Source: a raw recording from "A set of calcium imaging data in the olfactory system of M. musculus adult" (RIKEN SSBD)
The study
The authors use in vivo two-photon GCaMP imaging in adult mice to compare activity during nasal airflow (natural breathing, artificial sniffing or continuous flow) and during odors at several dilutions, in sensory neuron cell bodies, their axon terminals in olfactory bulb glomeruli, and mitral/tufted cell dendrites and cell bodies.

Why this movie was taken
It is one recording of that collection, from an anesthetized mouse, of mitral/tufted cell dendrites in glomeruli expressing GCaMP3 (brighter when calcium rises). The odor is amyl acetate, inferred from the file label 'Aa'; dilution, airflow condition and stimulus times are unknown, and there is no breathing trace. Both panels show the same 378 x 40 µm strip (0.66 µm per pixel, enlarged 3x). Top: fluorescence in gray, fixed contrast, lightly smoothed. Bottom: dF/F against the mean of 1-6 s, 4 µm blur: black no change, red +30%, yellow +80%, white +150% or more, blue -25%, cyan -50%. Frames are 0.089 s apart, each the mean of 2 scans, 0.0-49.8 s of a 50 s recording. No motion or bleaching correction; detector offset not subtracted. The recording was not chosen for what it shows and may be uneventful.

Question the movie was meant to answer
Does the dendritic calcium signal change during the recording, and if so when, where along the strip, and in which direction?

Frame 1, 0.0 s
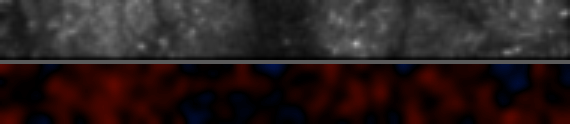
Mitral and tufted cells, the output neurons of the olfactory bulb, each send an apical dendrite into a glomerulus, where its tuft meets the axon terminals of sensory neurons that typically share one odorant receptor. Glutamate from those terminals depolarizes the tufts, and calcium enters through voltage-gated channels and NMDA receptors. GCaMP3 reports this as brightening, smoothed over some hundreds of milliseconds. Periglomerular and short-axon cells inhibit the tufts and limit sensory release, so an odor can excite one glomerulus and suppress its neighbor. Because sensory neurons can also respond to airflow pressure, breathing alone may drive this circuit. Amyl acetate should therefore test which glomeruli rise, fall or stay at their airflow-driven level.

Here the labeled dendrites form mottled neuropil in several fields tens of micrometers wide, probably individual glomeruli. A wide dark gap near mid-strip and narrower seams separate them, probably sparsely labeled periglomerular tissue or vessels. The tufts appear near rest: dF/F is weakly positive over much of the strip, with small negative patches, and no glomerulus stands out as a unit. Since this frame precedes the 1-6 s baseline, the slight excess could be ongoing airflow-related activity, early bleaching or noise; one frame cannot separate these.

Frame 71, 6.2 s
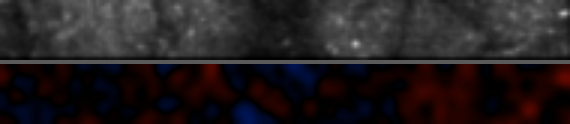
The tufts show ongoing, low-amplitude calcium fluctuations but no sustained odor response yet. The bright-punctum field mid-strip rises as a unit to about 12% at 2.8 s, and the glomerulus just across its seam falls almost as a unit to about 8% below baseline near 1.1-1.3 s, is weakly positive near 4 s while its neighbors dip, and is slightly positive again now. All field averages stay within about 12% of baseline.

Much of this activity is rhythmic. The bright-punctum tufts and their neighbors swing together roughly every half second, while the dark gap hardly changes. In other anesthetized mice, sensory terminals and mitral and tufted cells lock to the breath even without odor (PMC7378796), so breath-locked airflow input is probably the shared drive, with coupling among the tufts of each glomerulus helping them move together. There is no breathing trace to confirm this, and the slower swings could be spontaneous bursts; movement contributes little, since the bright puncta hold their places.

The widespread excess at 0 s did not persist. Its return in one glomerulus argues against bleaching alone there, while early bleaching remains possible elsewhere. One positive moment is not odor onset.

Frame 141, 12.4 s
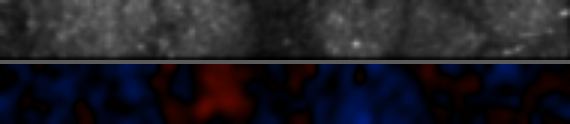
The tufts in one glomerular field now hold a small calcium elevation while the others keep fluctuating. This field borders the mid-strip gap, across from the field with the brightest puncta. Its signal is slightly positive through most of 7-12.4 s, averaging about 3% and reaching 6-7% near 11.5-11.8 s, with local patches near 10%. GCaMP3 decays within about a second, so if the rise is neural, continuing input or repeated bursts must sustain it. A weak odor response, altered airflow drive or slow spontaneous activity could do so; slow focal drift is also possible, and without stimulus times none can be chosen.

Across the gap, the bright-punctum tufts keep swinging about twice a second. They fall as a unit to about 11% below baseline at 10.0-10.1 s, rebound to about 4% above it by 10.3 s, and dip to about 10% below again near 11.7 and 12.3 s. These brief swings fit breath-locked drive better than steady inhibition, so the present dip is not evidence of lateral suppression by the elevated glomerulus.

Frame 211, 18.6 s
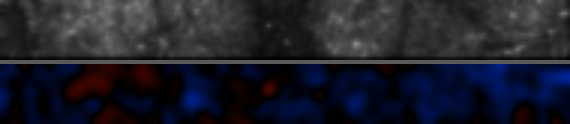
The small calcium elevation beside the mid-strip gap ends, and no glomerulus develops a sustained odor response. Tufts in that field fall from about 5% at 12.4 s to about 4% below baseline by 13.5 s, then regain 2-4% near 15.2-15.7 s before fading again. Loss within about a second would fit calcium clearance and GCaMP3 decay after input lapses. However, tufts in other fields, and the dark margin of the strip, also sink by several percent between 12.7 and 14 s. Part of the fall is therefore a shared baseline dip, and drift is not excluded as a cause of the earlier elevation.

Across the gap, the bright-punctum tufts average about 3% below baseline and keep swinging roughly every half second, from about 12% below to 5% above. The troughs and peaks most likely follow breath-locked airflow drive, as before, and need no lateral inhibition.

The glomerular field farther from the gap, beyond the formerly elevated one, is about 6% below baseline at 17.6 s and patchily positive at 18.6 s. It is slightly positive at 17.9 s too, so this is one of its recurring small swings and not odor onset.

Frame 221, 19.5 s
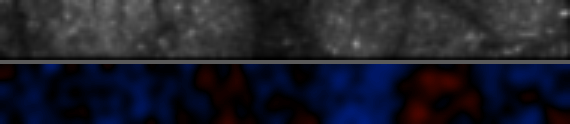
The tufts swing together through one more breath-like cycle, and the glomerulus just across the seam from the bright-punctum field rises highest. Its calcium climbs from about 9% below baseline at 18.9 s to about 5% above at 19.3-19.4 s, and is still slightly positive at 19.5 s. The bright-punctum tufts rise from 8% below to baseline by 19.2 s and fall back, and the fields on either side of these two also rise by 5-10 points at the same moment.

A swing shared in time by separate glomeruli, which return to different levels, fits common airflow input arriving with one breath, probably amplified by coupling among the tufts of each glomerulus. Its size is no larger than swings seen earlier, so it is not by itself odor onset. The bright-punctum tufts rise with their neighbor before falling, which argues against inhibition by that neighbor. The field beside the mid-strip gap stays within about 2% of baseline. A spontaneous burst or the first trace of odor remains possible; persistence or repetition would help separate them.

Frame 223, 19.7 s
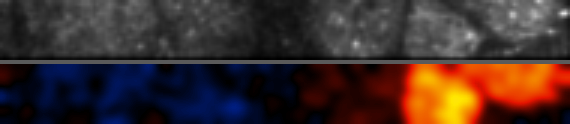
Tufts in two neighboring glomeruli now fire a strong, nearly synchronous calcium response, far above the earlier fluctuations. The glomerulus across the seam from the bright-punctum field climbs from about 3% at 19.5 s to 20% at 19.6 s and nearly 60% at 19.7 s, with over 75% in its far part. The next glomerulus goes from about 5% below baseline to 14% and then 45%. Dendritic texture brightens in place while the tissue below the second stays near baseline, arguing against movement.

Dendritic coupling is mainly confined within a glomerulus, so this joint rise suggests a shared sensory volley, probably amyl acetate arriving with an inhalation. Airflow-driven input remains possible; persistence will help decide. The larger rise in the first could reflect stronger input.

The bright-punctum tufts turn weakly positive, to about 6%, so they are not inhibited; scattered light could contribute. Across the mid-strip gap, the glomerulus beside the gap does the opposite: it was at baseline until 19.5 s and falls to about 5% below it as the pair fires. This could be the start of lateral inhibition or a loss of its own sensory input. The far glomerulus is slightly negative, within its usual range.

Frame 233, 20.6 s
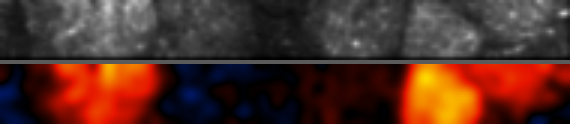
The response becomes a sequence: tufts in the first two glomeruli are driven a second time, and a third glomerulus then joins them. Calcium in the stronger glomerulus falls to about 33% and in its partner to about 17% by 20.1 s, then both peak again near 20.3 s, at about 96% and 67%, and decline by 20.6 s. Peaks at 19.8 and 20.3 s suggest successive inhalations, since anesthetized mice often breathe at about 2 Hz. The bright-punctum tufts also swell to about 20% at 20.3 s and fall back, probably from weak shared input or scattered light.

The glomerulus farthest across the mid-strip gap stays near baseline until about 20.3 s, then reaches 17% by 20.4 s and about 33% by 20.6 s, its brighter dendrites over 45%, while the first pair declines. Less sensitive receptors, slower odor access or early inhibition could delay it.

The glomerulus between it and the gap, level before the response, dips to about 7% below baseline with the pair's first pulse and 10% below with the second. This timing excludes slow bleaching and, since its first dip precedes the far glomerulus's rise, makes that glomerulus an unlikely source. Inhibition recruited by the pair, or reduced sensory input, could cause it.

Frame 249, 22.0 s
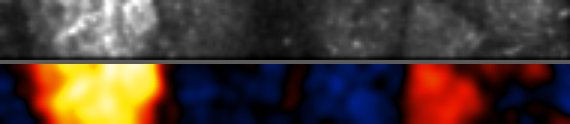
Tufts in the two sides of the strip now cycle out of step, and the balance of activity shifts to the late glomerulus. The pair peaks together at 20.8, 21.3 and 21.8 s. In the stronger one these peaks shrink from about 105% to 85% and 70%, with troughs falling from about 57% to 27% at 22.0 s; in its partner the peaks fall faster, from 58% to 24%. The late glomerulus peaks at 20.6, 21.15, 21.6 and 22.1 s, about half a cycle away, climbing from about 33% to nearly 100% as its dendritic streaks brighten in place.

Regular pulses every half second strengthen the case for breath-locked sensory input, with each glomerulus responding at its own phase. In other anesthetized mice, glutamate input to these dendrites also differs between glomeruli in latency and in whether it builds or adapts over inhalations (PMC8059884). That could explain both the rise in the late glomerulus and the decline in the pair. Inhibition between the two sides is possible but unproven.

The bright-punctum tufts pulse weakly with the pair, then fall about 7% below baseline at 22.0 s while their neighbor stays elevated, so scattered light alone cannot explain them. The glomerulus between the late one and the gap remains 2-8% below baseline, lowest near the pair's peaks.

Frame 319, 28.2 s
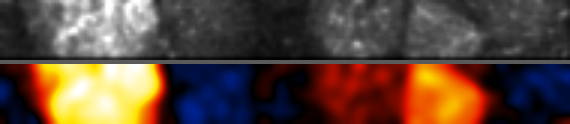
Amyl acetate input, if that is the driver, now sustains an unequal pattern, pulsing about 1.9 times a second. The late glomerulus climbs until each peak averages about 130-135% from 24 s on, its brightest parts reaching 150% or more, and falls only to about 100% between peaks. Its calcium therefore adds up across breaths, with little adaptation.

The stronger glomerulus of the pair dips briefly, to peaks of about 60% at 22.3 s, then recovers to 80-90%, so its early decline was not lasting adaptation. Its partner fades but is not silenced: it keeps pulsing in step, with peaks of about 20% at 22-23 s and about 15% near 25 s, later only just reaching above a slightly low baseline. Adaptation of its receptors could weaken each volley.

The bright-punctum tufts are newly recruited. Nearly flat at 22-22.6 s, they begin pulsing with the pair at 23.3 s and reach 30-35% at 25.4-26.0 s. The pair does not grow in parallel, so scattered light cannot explain this; input that facilitates over repeated inhalations could.

The glomerulus beside the late one stays about 7% below baseline throughout. Sustained inhibition is possible, but in other mice such suppression usually accompanied reduced glutamate input (PMC8059884).

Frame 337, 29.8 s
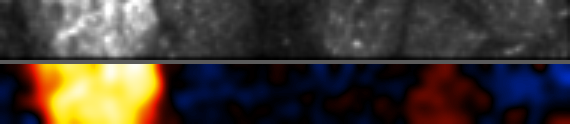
Tufts in the stronger glomerulus of the original pair lose their rhythmic drive, while the late glomerulus stays strongly active. The stronger one pulses to about 75% at 28.65 and 29.2 s, dipping to about 30% between, then decays to 24% at 29.6 s and 8% at 29.8 s, when another pulse was due. Calcium clearance and GCaMP3 decay fit this fall. The bright-punctum tufts, pulsing in phase to about 25-30%, stop at the same breath, and so does the weakened partner, whose last small peak is also at 29.2 s. Three glomeruli ending together suggests shared input.

Losing them together about 10 s after the response began suggests that odor delivery has ended. A missed breath is less likely, because the late glomerulus still pulses on time, to about 130% at 29.55 s. Its drive outlasts theirs; more sensitive receptors or lingering odor could sustain it.

Its suppressed neighbor eases from about 8% below baseline at 28.2 s to 3-4% below at 29.8 s, with small dips at the other side's peaks. Bleaching would not reverse, so inhibition or withdrawn sensory input becomes likelier. The small pulses alone prove little, since light from the oppositely phased late glomerulus could shape them.

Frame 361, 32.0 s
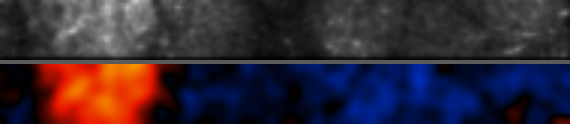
The odor response is now shutting down across the strip, and the late glomerulus ends last, one shrinking volley at a time. Its tufts keep pulsing every half second, with peaks of about 123% at 30.0 s, 106% at 30.5 s, 85% at 31.0 s, 62% at 31.5 s and nearly 50% at about 32.0 s. The peaks lose roughly a fifth to a quarter per breath from 30.5 s on, a decline slower than GCaMP3 decay alone, so weakening sensory volleys probably still arrive. The unbroken rhythm shows that breathing goes on, which makes odor offset a better explanation for the silent pair than a missed breath. Lingering odor or more sensitive receptors could prolong the late response.

Tufts in the stronger glomerulus of the pair get no further odor-sized pulse and slip below baseline from 30.3 s, to about 7-10% below by 32.0 s. Adapted receptors giving less airflow drive, or post-odor inhibition, could cause this undershoot, but widespread weak negativity leaves drift possible.

The late glomerulus's neighbor is back at baseline by 30.5 s, about a second after the pair stops and while the late one is still near 100%. Its suppression therefore followed the pair or the odor, not activity in the late glomerulus. It dips weakly again near 31.7 s, as do other fields.

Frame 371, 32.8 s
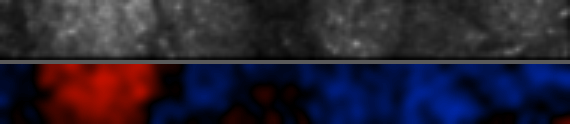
The late glomerulus keeps receiving weakening odor-evoked volleys. Calcium in its tufts is near 48% at 32.1 s, sags to about 27% at 32.3 s, recovers to about 35% at 32.5 s across the field, then falls to about 16-19% by 32.8 s as the dendritic streaks lose contrast. The recoveries are about 0.5 s apart, continuing the breath rhythm that paced the main response, so weak volleys from lingering odor probably still reach it. The falls between them fit calcium clearance and GCaMP3 decay, and another volley would be due at about 33.0 s.

Tufts in the stronger glomerulus of the original pair sink further, to about 11-13% below baseline, without pulses. Lasting more than 2 s, this undershoot is too long for indicator decay; adapted sensory input or post-odor inhibition could sustain it. The bright-punctum tufts and the late glomerulus's neighbor are only about 3-8% below baseline, so drift shared across the strip can explain part of the undershoot but not all of it.

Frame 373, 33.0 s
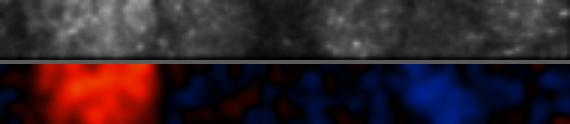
The late glomerulus receives another excitatory volley on schedule. Calcium in its tufts rebounds from about 16-20% at 32.8 s to about 24% at 32.9 s and 28% at 33.0 s, across nearly the whole field, with the brightest part above 35%, and an oblique dendritic streak regains contrast in place. The rise comes about 0.5 s after the recovery at 32.5 s, continuing the earlier rhythm. Clearance alone cannot raise calcium, so breath-locked sensory input probably persists, carried by lingering odor or by airflow acting on still-excitable tufts.

The suppressed neighbor and bright-punctum tufts drift back toward baseline together, by less than the late glomerulus rises. Bleaching would not reverse this way, but a small strip-wide fluctuation could, so release from inhibition is not shown. The stronger glomerulus of the original pair stays about 10% below baseline, making its undershoot more glomerulus-specific and favoring adapted input or post-odor inhibition.

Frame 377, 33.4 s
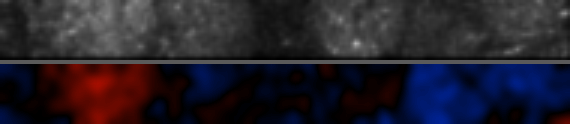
The late glomerulus runs down again after its small volley, which was brief. Calcium in its tufts falls from about 28% at 33.0 s to 20% at 33.1 s, then to about 11% by 33.4 s. Halving within roughly 0.3 s fits calcium clearance and GCaMP3 decay with little new input. The oblique dendritic streak stands out longest, at 33.2 s, perhaps because that dendrite is more strongly labeled or clears more slowly. The next volley would be due about now, so another rebound remains possible.

As this glomerulus falls, the bright-punctum tufts rise to only about 4% at 33.2 s and fade by 33.4 s. This is within their usual breath-sized swing and could be weak airflow drive. The stronger glomerulus beside them does not join, staying about 10% below baseline, so adapted input or local inhibition probably still holds it down. Its original partner also turns more negative, to about 9-10% below by 33.4 s, although drift could contribute.

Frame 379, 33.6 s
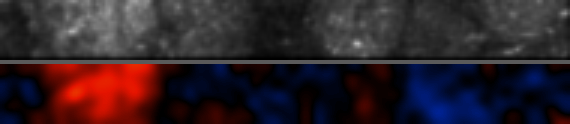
Another excitatory volley reaches the late glomerulus about when its rhythm predicted, so its tufts are still being driven more than 4 s after the other side's last pulse. Their calcium doubles from about 11% at 33.4 s to about 22% at 33.5-33.6 s, with the brightest part near 30%, and stops at the seam with the suppressed neighbor. The oblique dendrite and the tufts beside that seam lead, and the tissue between them fills in by 33.6 s; some dendrites may receive stronger or earlier input, though noise could produce such a small lag.

The rebound comes about 0.5 s after the last one and is nearly as large, favoring breath-locked sensory input over passive decay. Because swings this large were not seen here before the odor response, lingering odor seems likelier than ordinary airflow drive.

Tufts in the stronger glomerulus of the pair remain about 8-10% below baseline. Its partner dips to about 12% below, then relaxes to 4% below by 33.6 s, so bleaching cannot explain all its negativity.

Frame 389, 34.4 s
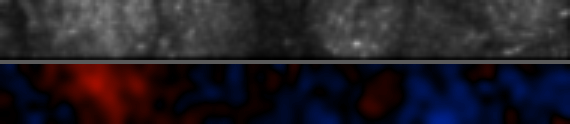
The late glomerulus receives a third excitatory volley of similar size, so its remaining input holds up over these breaths. Calcium in its tufts falls from about 23% at 33.6 s to 12-14% at 33.7-33.8 s, rebounds across nearly the whole field to about 25% at 34.0 s, then decays to about 9% by 34.4 s. The peaks at 33.0, 33.6 and 34.0 s fit breath-locked sensory volleys, with clearance between them. Lingering odor could drive them, or post-odor airflow acting on more excitable tufts.

The bright-punctum tufts rise together to about 10% at 34.2 s, as the late glomerulus declines, and mostly fade by 34.4 s. Before the odor the two fields rose and fell nearly together. Their offset now, with the late glomerulus peaking almost 0.2 s earlier, resembles the shifted timing of the odor response and favors lingering odor over ordinary airflow drive. The rise stops at the seam with the stronger glomerulus, which stays about 6-10% below baseline, so movement or scattered light is unlikely. The late glomerulus's formerly suppressed neighbor is at or just above baseline, so no inhibition is evident there now.

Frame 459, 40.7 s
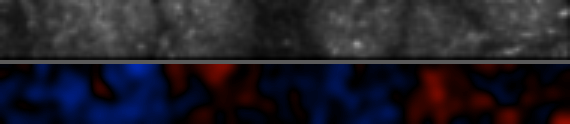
Tufts in the late glomerulus finally lose their odor-evoked excitation, while those in the stronger glomerulus of the original pair come out of their undershoot. The late glomerulus receives one more weak volley, to about 11% at 35.1 s, and a trace near 35.6 s, then is at baseline by about 36.3 s and 6-7% below it by 40.7 s. Clearing of lingering odor could explain the loss. Its breath-rate swings are now roughly a third of their pre-odor size, so its ordinary airflow drive is probably depressed too, by adapted sensory neurons or inhibition. A small patch in the middle of the field stays slightly positive while the oblique dendrite does not, which may be a local baseline error.

The stronger glomerulus stays about 6-8% below baseline until 38.3 s, hovers near it from 38.4 s, dips again at 39.3-39.8 s, then rises to about 7-10% for roughly a second from 40.0 s. Bleaching would not reverse, so recovery from sensory adaptation or post-odor inhibition is likelier. The rise matches its largest pre-odor fluctuations, so it probably marks returning spontaneous or airflow-driven activity and not a second odor response.

The bright-punctum tufts already pulse to about 10% at 37.8, 38.4 and 38.9 s, so breath-locked drive elsewhere is intact.

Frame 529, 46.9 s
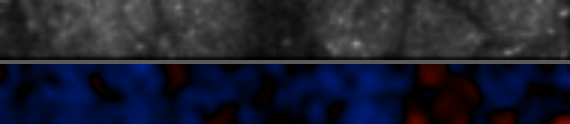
The mitral and tufted tufts settle into low, fluctuating activity, with no second odor response. In the stronger glomerulus of the original pair, the rise at 40.7 s is gone by 41.7 s and the tufts are about 5% below baseline at 42.7 s. They rise briefly to about 8% at 43.6 s with the bright-punctum tufts and the original partner, and are weakly positive again at 46.9 s. The return from undershoot is therefore intermittent, probably brief airflow-driven or spontaneous bursts on a slightly low baseline.

The late glomerulus stays mostly 4-10% below baseline, averaging about 6%. The bright-punctum tufts average only about 3% below and still swing each breath, from about 10% below at 42.7 s to 8% above near 42.0 s, so their dips are momentary. In the late glomerulus these breath-rate swings remain about a third of their size before the odor, which loss of baseline light alone would not cause. Reduced airflow input through adapted sensory neurons, or lasting inhibition, is therefore likelier there, while bleaching or drift may add to the low mean. The formerly suppressed neighbor averages about 2% below baseline, so no lasting inhibition is evident there.

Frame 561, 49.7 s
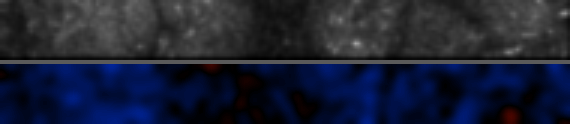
The tufts end the recording in weak, shifting activity, without a second odor response. Tufts in the stronger glomerulus of the original pair and the bright-punctum tufts rise together to about 5% at 47.2-47.3 s. The stronger glomerulus rises again to about 4% at 48.3 s, this time with its original partner, then falls to about 8% below baseline by 49.3 s while the bright-punctum field is slightly positive. The bright-punctum and partner fields keep their breath-rate swings, so brief airflow-driven input probably continues, with spontaneous bursts or noise adding to changes this small.

The late glomerulus shows at most a faint upward ripple and stays about 3-9% below baseline, with its breath-rate swings still much smaller than before the odor. Because its neighbors keep theirs, lost airflow input through adapted receptors, or lasting post-odor inhibition, is likelier there than bleaching alone, though local focal drift remains possible. By 49.7 s most of the strip is weakly negative, and even the dark margin averages about 2% below baseline, so some shared decline probably contributes too.

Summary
Mitral and tufted cells receive sensory glutamate through tufts in glomeruli, where local inhibition shapes the response. GCaMP3 reports the resulting calcium. Until about 19.5 s, the tufts only fluctuated within about 12% of baseline, partly in a shared rhythm near 1.8 Hz, probably breathing. At 19.6-19.7 s two neighboring glomeruli rose steeply together, and a third, across the mid-strip gap, joined from 20.4 s. All then pulsed about 1.9 times a second, the late one half a cycle out of step. The pair's weaker member faded but kept pulsing; it, the stronger one and the bright-punctum glomerulus, recruited to 30-35% from 23.3 s, all gave their last pulse at 29.2 s. The late glomerulus reached about 135% on average at its peaks from 24 s, began to decline at 30 s, and ran down through shrinking volleys until 35 s. Its neighbor dropped about 7% from the pair's first pulse until 30.5 s. Afterward, activity was weak, without a second response. Amyl acetate delivered for about 10 s probably drove this sequence, but stimulus times are unknown.

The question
Yes: dendritic calcium rises in four of five glomerular fields and falls in the fifth. The movie answers when, where and in which direction clearly for the increases. The frame at 19.7 s shows the pair rising while the late glomerulus is still slightly negative; 29.8 s shows the late one strongly active as the stronger member of the pair ends; 33.6 s shows its residual volley and the other's undershoot. The neighbor's decrease is small but starts and stops with the response, so bleaching does not explain it. The later undershoots, about 7-13%, are less certain, because most of the strip is weakly negative by 49.7 s. The cause, odor or airflow, is not settled without stimulus and breathing records.

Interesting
1. The late glomerulus starts 0.8 s after the pair, pulses half a cycle out of step, and outlasts it by about 6 s. Before the odor it fluctuated nearly in step with the others, so the odor shifted its timing. Slow odor access and clearance or early inhibition could contribute; in other mice, input latency varies between glomeruli (PMC8059884). The timing is firm, its cause uncertain. Record respiration, vary dilution, and image sensory terminals in the same glomeruli.

2. Starting from the same breath, one glomerulus fades from 67% to about 5-15% peaks while the other recovers to 80-90%, and the bright-punctum glomerulus is recruited only after 3.5 s. Adapting and facilitating sensory input would explain this; local inhibition could too. I am confident of the divergence, not the mechanism. Terminal imaging with and without GABA-B block would help separate them.

3. The late glomerulus's neighbor falls before the late one rises and recovers while it is still near 100%, so its suppression follows the pair or the odor. Lateral inhibition or reduced glutamate input could cause it, and other work favors reduced input (PMC8059884). The timing is firm, the mechanism open. Image glutamate in that glomerulus, with local GABA-A block.

4. After the response, the late glomerulus's breath-rate swings shrink to about a third while the bright-punctum field's do not, and the stronger one sits below baseline from about 30.5 to 38 s. Adapted sensory neurons losing airflow drive, or lasting inhibition, could explain this; confidence is moderate. Repeat trials with blank controls and a calcium-insensitive reference.

